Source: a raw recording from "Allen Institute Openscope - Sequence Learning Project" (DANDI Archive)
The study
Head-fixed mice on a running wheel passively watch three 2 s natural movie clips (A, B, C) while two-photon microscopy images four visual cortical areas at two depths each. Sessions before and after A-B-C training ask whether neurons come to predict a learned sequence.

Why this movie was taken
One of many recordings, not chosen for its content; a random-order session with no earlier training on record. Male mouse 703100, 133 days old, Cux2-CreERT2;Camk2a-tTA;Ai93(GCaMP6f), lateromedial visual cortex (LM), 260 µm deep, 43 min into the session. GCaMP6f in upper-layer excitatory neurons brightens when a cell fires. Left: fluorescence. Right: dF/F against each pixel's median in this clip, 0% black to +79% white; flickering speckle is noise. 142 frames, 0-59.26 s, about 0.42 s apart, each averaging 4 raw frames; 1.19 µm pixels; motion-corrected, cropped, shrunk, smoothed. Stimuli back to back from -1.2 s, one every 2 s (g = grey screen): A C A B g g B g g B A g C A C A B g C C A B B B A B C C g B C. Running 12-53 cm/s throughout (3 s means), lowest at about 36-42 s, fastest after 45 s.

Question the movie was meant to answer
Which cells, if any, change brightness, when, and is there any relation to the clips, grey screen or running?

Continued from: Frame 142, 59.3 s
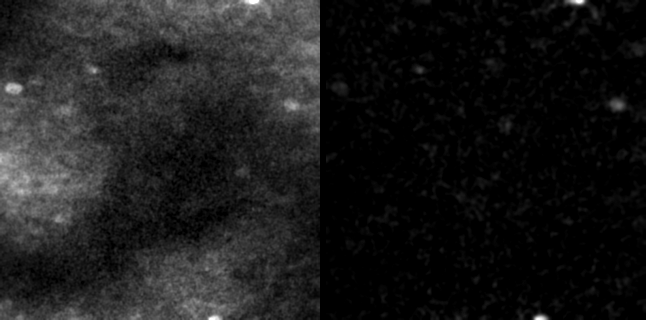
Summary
Excitatory neurons in upper-layer LM fire sparse bursts. Calcium entry brightens GCaMP6f, which then fades over several frames as calcium is cleared. Throughout the minute, small and changing groups of cells took turns, but several returned at the same point of the same stimulus. An upper-left neuron burst 0.7-1.2 s into B at 31.9, 42.0, 45.8 and 58.0 s. A lower-centre soma rose 1.6-1.9 s into six Bs, clearly at 18.5 and 44.6 s. A lower left-edge soma rose within 0.6 s of four of five clip-to-grey switches (7.1, 13.4, 21.0 weakly, 33.2 s), and again in both Cs that followed grey (24.0, 35.7 s). Two lower somata fired in both C-C pairs (37.4 and 52.5-53.0 s). Other cells fired without a repeat, such as a lower-right neuron in grey at 8.4 s. Near silence came in C (28.6 s), grey (34.5, 55.9 s) and B (41.2, 49.6 s). Diffuse signal fell after all five clip-to-grey switches and rose after all five returns to a clip.

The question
The movie shows which cells brightened and when, and it does show a relation to the stimuli. Across the field, activity patterns were more alike between repeats of one stimulus than between different stimuli (shuffle p about 0.0002), and no shifted version of the stimulus order did as well. The effect is clear for B, C and grey and weak for A. Of about 100 active spots, three stand out after correction for the number tested: the lower left-edge soma (grey, and C after grey), the upper-left neuron (B) and a left-side soma (mainly C; 24.0, 35.7 s). None responded on every repeat; the upper-left neuron was silent in the first three Bs. Sparse, episodic and variable firing is also reported for natural movies in V1 (PMC8397750). The diffuse signal probably follows visual drive to neuropil, which responds reliably to visual stimuli in V1 (PMC5519560). It scales with local brightness, which argues against stray screen light alone, but a contribution from focus cannot be excluded. Neither the share of active cells nor diffuse signal followed 3 s running speed. Few repeats limit all of this. Prediction is not testable here.

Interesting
1. The lower left-edge soma tends to fire as a clip ends, and three upper-left somata fired together in two separate greys (about 9 and 22.3 s). A clip-offset response, a preference for grey, or spontaneous activity released without a clip could explain this. I am fairly confident in the soma's repeats and less so in the group. Varying the length of grey, with many repeats, would separate offset from grey.

2. A curved right-hand process stayed active from 15.6 s through grey into B at 18.5 s, ending as a rounded body, and lit again at 51.3 and 53.4 s in C. This could be sustained spiking or a local dendritic calcium event. I am sure of its return, but not of the cause. Fast multi-plane imaging of soma and dendrite together would distinguish them.

3. The left-edge neuron is bright at rest yet burst 1.2-1.3 s into two Cs (2.1, 24.0 s) and not in later ones. High indicator expression or frequent baseline firing could explain the resting brightness, and changing gain the failures. I am confident in the observation only. Targeted electrical recording, plus a measure of indicator level, would separate these.

